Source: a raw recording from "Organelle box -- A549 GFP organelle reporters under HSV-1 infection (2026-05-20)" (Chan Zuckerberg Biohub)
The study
Live A549 human lung adenocarcinoma cells, each well carrying one of eight GFP-tagged organelle markers, are left uninfected or given mCherry-tagged herpes simplex virus 1 (HSV-1) at MOI 3 and imaged every 3 hours on a spinning-disk confocal.

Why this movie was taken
It is one of many fields collected to record organelle reporters with and without infection; it was not chosen for what it shows and may be uneventful. This is an infected field, well C4; uninfected fields of the same marker are in well D4. Four panels show one field: top left, GFP-tagged EEA1 (early endosomes), a maximum projection that may not span the full cell depth; top right, label-free phase, one plane; bottom left, virus mCherry, which fills infected cells, one plane; bottom right, Hoechst (DNA), one plane. Scale 0.349 µm per pixel. Only 3 frames, at 0, 3 and 6 h after virus was added; later frames had no cells in focus and were cut. Cells can move, divide or detach unseen between frames. Fluorescence is reduced in size, gamma 0.7, fixed contrast; bright parts can saturate. Bleaching, drift and focus are uncorrected.

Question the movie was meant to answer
Do the EEA1 signal, cell shape, nuclei and viral mCherry change over the first 6 h after virus addition, and in which cells?

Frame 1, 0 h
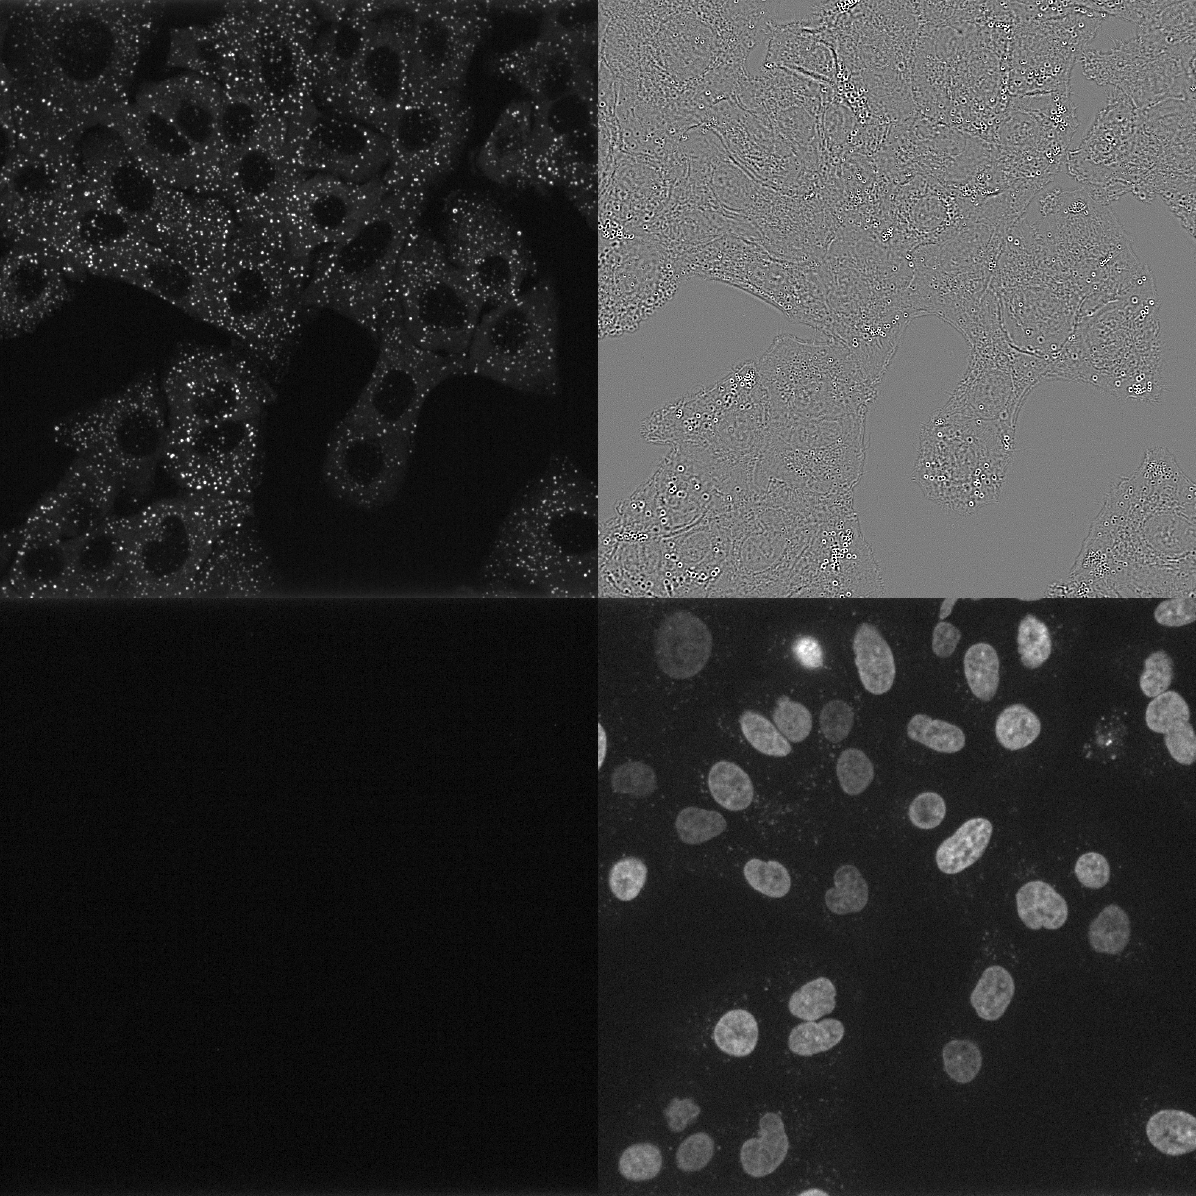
These A549 lung epithelial cells are in their starting state, with active endocytic systems and no detectable viral gene expression. Their early endosomes receive freshly internalised membrane and cargo, then sort it for recycling or degradation. EEA1 is a tether that cycles between cytosol and membrane, binding early endosomes through Rab5 and the lipid PI3P and helping them fuse. Both pools appear here: discrete EEA1 puncta fill the cytoplasm over a faint diffuse haze, while the nuclei exclude the protein. Puncta are larger and brighter in some cells, notably one with two apposed nuclei in the lower island, and sparse in others, such as the cell at the tip of the finger-like extension, so endosome load or reporter level already varies before infection can explain it.

The experiment asks whether HSV-1 alters this compartment. In other work, the virus enters by fusion at the plasma membrane or after endocytosis, depending on cell type (PMC3192061), then delivers its DNA to the nucleus. The mCherry reports later expression, so its absence now does not rule out bound or entering virus.

The cells form a spread, nearly continuous sheet with open edges, covering almost four fifths of the field. Most nuclei are smooth ovals with finely textured chromatin. One compact, very bright nucleus could be dying or near mitosis. One scattered Hoechst patch lies over a cell's nuclear region and is probably dye in cytoplasmic bodies around an out-of-focus nucleus. Both are too early to blame on virus.

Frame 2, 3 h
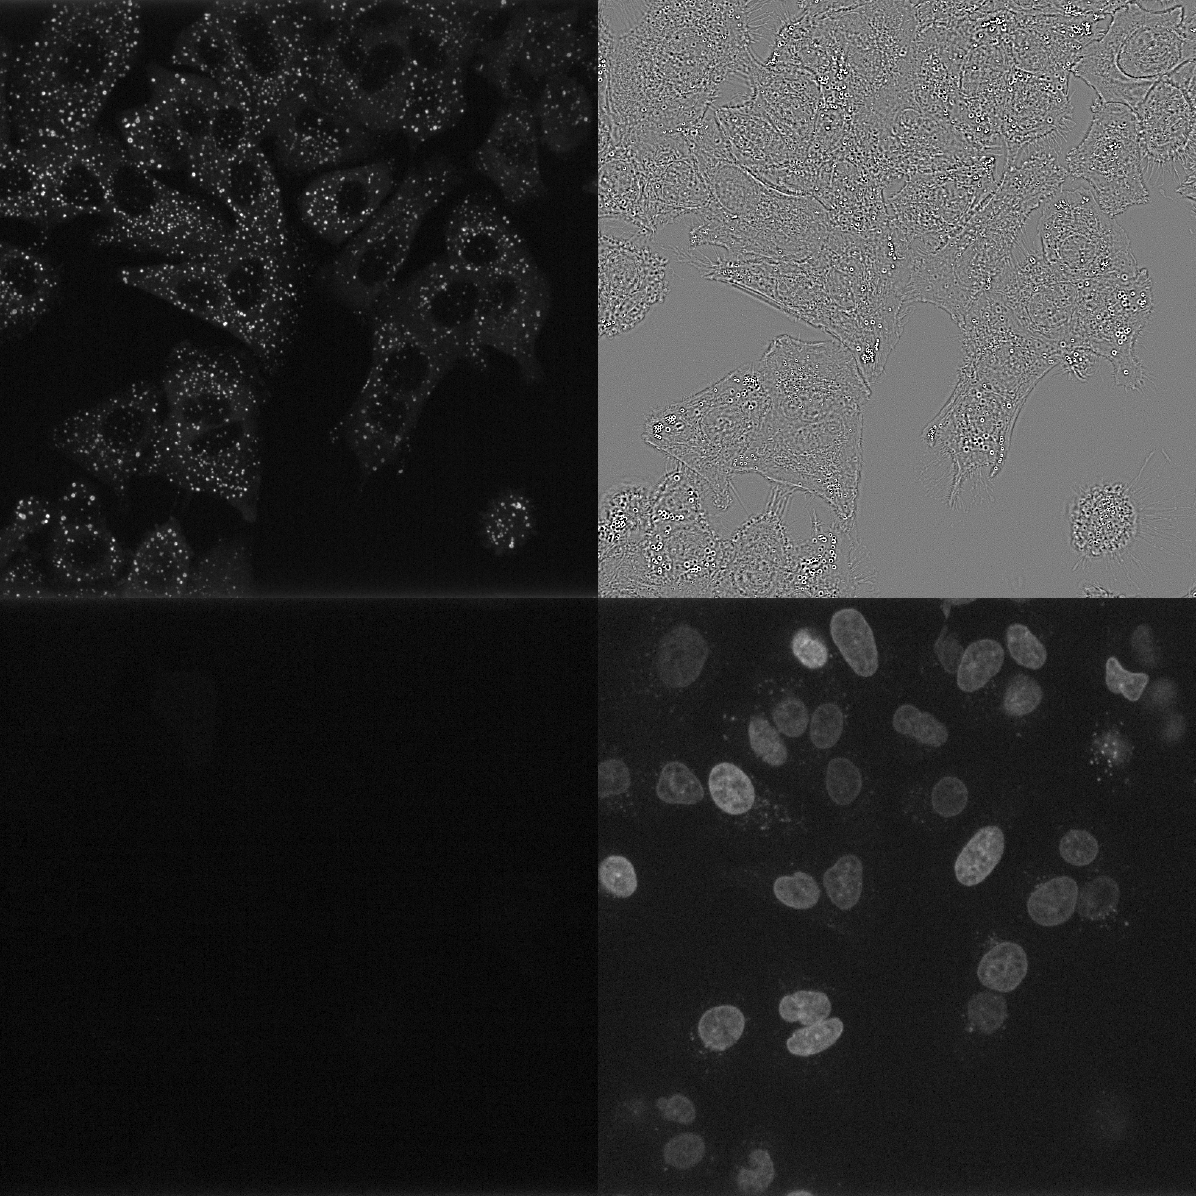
Within 3 h, the A549 cells have started to pull in their edges and loosen their hold on neighbours and substrate, so covered area falls from about 78% to 69%. Gaps open within the sheet, and the cell at the tip of the finger-like extension draws its nucleus about 18 µm toward its neighbour, leaving thin retraction fibres that mark adhesions still holding. The isolated lower-right spread cell has probably become the small rounded one ringed by fibres, its nucleus lifted out of the Hoechst plane. Raised actomyosin tension or weakened adhesion would do this. Uninfected fields of the same marker stay spread over this interval, which favours an effect of the virus inoculum over imaging stress, although only one well of each was compared.

Viral expression is probably beginning in a few cells: an upper-left cell shows a faint mCherry haze, and fainter ones mark the right-edge, tip and a bottom cell, while many others retract without detectable signal. The right-edge nucleus already has an off-centre zone poor in Hoechst. EEA1 puncta persist, so endosomes still recruit the tether, but there are about a quarter fewer and they are sparser per cell area. Rounding cells taller than the projection could account for part of that.

Most nuclei are much dimmer, by more than in uninfected fields. One bright oval nucleus keeps its signal, arguing against uniform bleaching; nuclei leaving the plane or altered DNA staining could explain it. The compact bright nucleus is now a larger oval, arguing against death.

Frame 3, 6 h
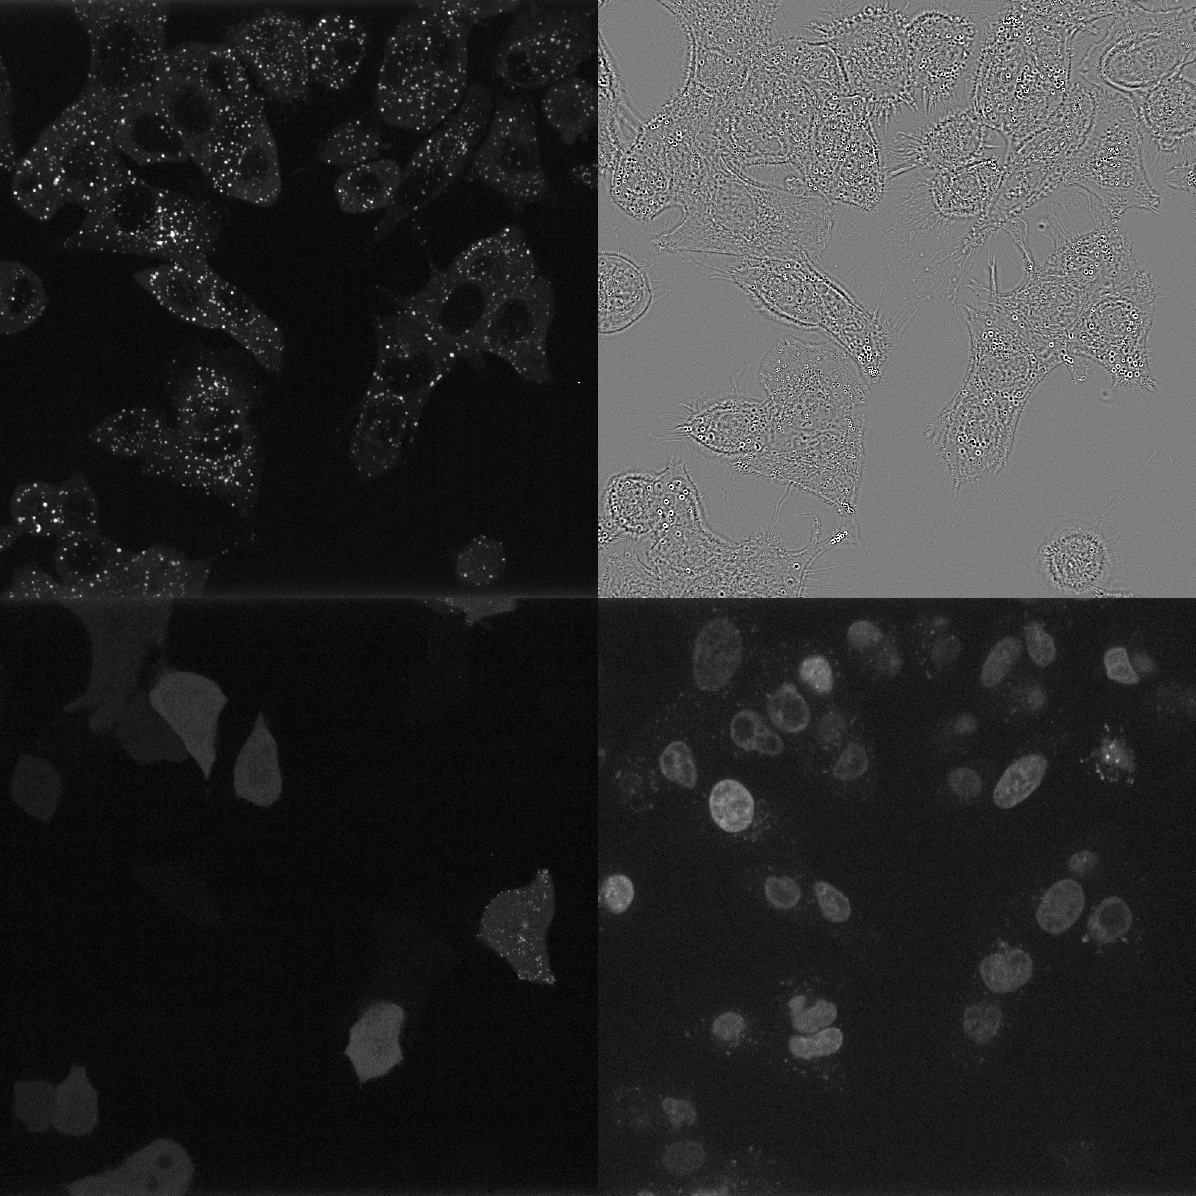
By 6 h, HSV-1 gene expression is established in a subset of A549 cells. About fourteen now carry clear mCherry, at very different levels. The tip cell is strongest, and it, the bright upper-left cell, the right-edge cell and a bottom cell sit where faint haze appeared at 3 h, supporting that as early expression. The rounded cell is barely above background. Uneven viral dose and entry timing probably explain the spread.

Several positive cells have remodelled their nuclei, with Hoechst now forming a rim around a dark centre, clearest in the upper-left cell, its neighbour and the right-edge cell, where the centre falls to roughly half to two thirds of the rim. Viral replication compartments pushing host chromatin outward would do this, as seen from about 4 h in Vero cells (PMC6832731), though one plane cannot prove it. The bright oval nucleus in an mCherry-negative cell keeps its texture and brightness, and the strongly positive tip cell has no clear rim. The right-edge cell also holds mCherry puncta, perhaps protein assemblies or endocytic cargo.

Retraction continues in positive and negative cells alike, and cover drops to about 60%, so mCherry does not predict it. EEA1 puncta keep falling across the field, to roughly half their starting number and about 30% fewer per cell area, with equal density in positive and negative cells. The tip cell was sparse throughout. Puncta cluster beside the bright negative nucleus; in infected fibroblasts early endosomes gather there before a late viral protein appears (PMC7948757), so undetected infection is possible. Endosome loss therefore does not track mCherry.

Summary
EEA1 tethers incoming endocytic membrane in these A549 cells, while HSV-1 delivers its genome to the nucleus and turns on viral genes there. At 0 h the cells form a spread sheet with EEA1-positive endosomes throughout the cytoplasm, finely textured nuclei and no detectable mCherry. By 3 h many cells have retracted, leaving fibres and gaps, and one isolated cell has probably rounded up, although mCherry amounts to faint haze in about four cells. By 6 h about fourteen cells express mCherry at very different levels, and several of them have nuclei with a Hoechst rim around a dark centre. That pattern fits viral replication compartments pushing host chromatin outward, although the movie has no marker for them. EEA1 puncta persist, so early endosomes still recruit the tether, but their number falls by nearly half across the field, in positive and negative cells alike. Retraction therefore becomes widespread before viral expression is readily detectable.

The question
All four change. Viral mCherry is absent at 0 h, barely detectable in about four cells at 3 h, and clear in a subset at 6 h. Cells retract in both mCherry-positive and mCherry-negative cells, with cover falling from about 78% to 69% to 60%. Nuclei hollow out in some positive cells, best seen at 6 h; most nuclei also dim by more than half, but one bright oval nucleus does not, so uniform bleaching is an insufficient explanation. EEA1 puncta fall from about 1,800 to 1,340 to 970, and by about 30% per cell area, without following mCherry. In three uninfected D4 fields cover held or rose and puncta stayed nearly constant over 6 h, while Hoechst dimmed less. This links retraction and puncta loss to the infected well, but one well per condition, uncertain cell identities and a projection that may miss the tops of rounded cells leave the cause and true size of the EEA1 loss open.

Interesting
1. Retraction precedes readily detectable mCherry and includes cells still negative at 6 h, yet uninfected fields stay spread. Virion proteins, undetected early infection, signals from neighbours or inoculum components could each weaken adhesion. The timing is fairly certain, the cause is not. Compare UV-inactivated virus, mock inoculum and immediate-early ICP4 staining.

2. Nuclear remodelling does not seem to scale with mCherry. Rimmed nuclei occur in the bright upper-left cell but also in its dimmer neighbour, and the right-edge nucleus was already changing at 3 h with only faint mCherry, whereas the tip cell, the strongest of all, lacks a clear rim. Reporter output and genome replication may be partly uncoupled. Confidence is moderate to low in one plane, since nucleoli also darken centres; test with ICP8 staining, z-stacks and a viral polymerase inhibitor.

3. The right-edge cell holds mCherry puncta over its diffuse signal at 6 h. Most positive cells here look smooth, but a cell cut by the upper border also has puncta, as do some cells in other fields of the well. The puncta show no match to EEA1 spots, although the two signals come from different depths. They could be protein aggregates, lysosomal mCherry or virus-derived structures. The puncta are clear, their identity is unknown. Test with LAMP1 and capsid staining in matched planes.

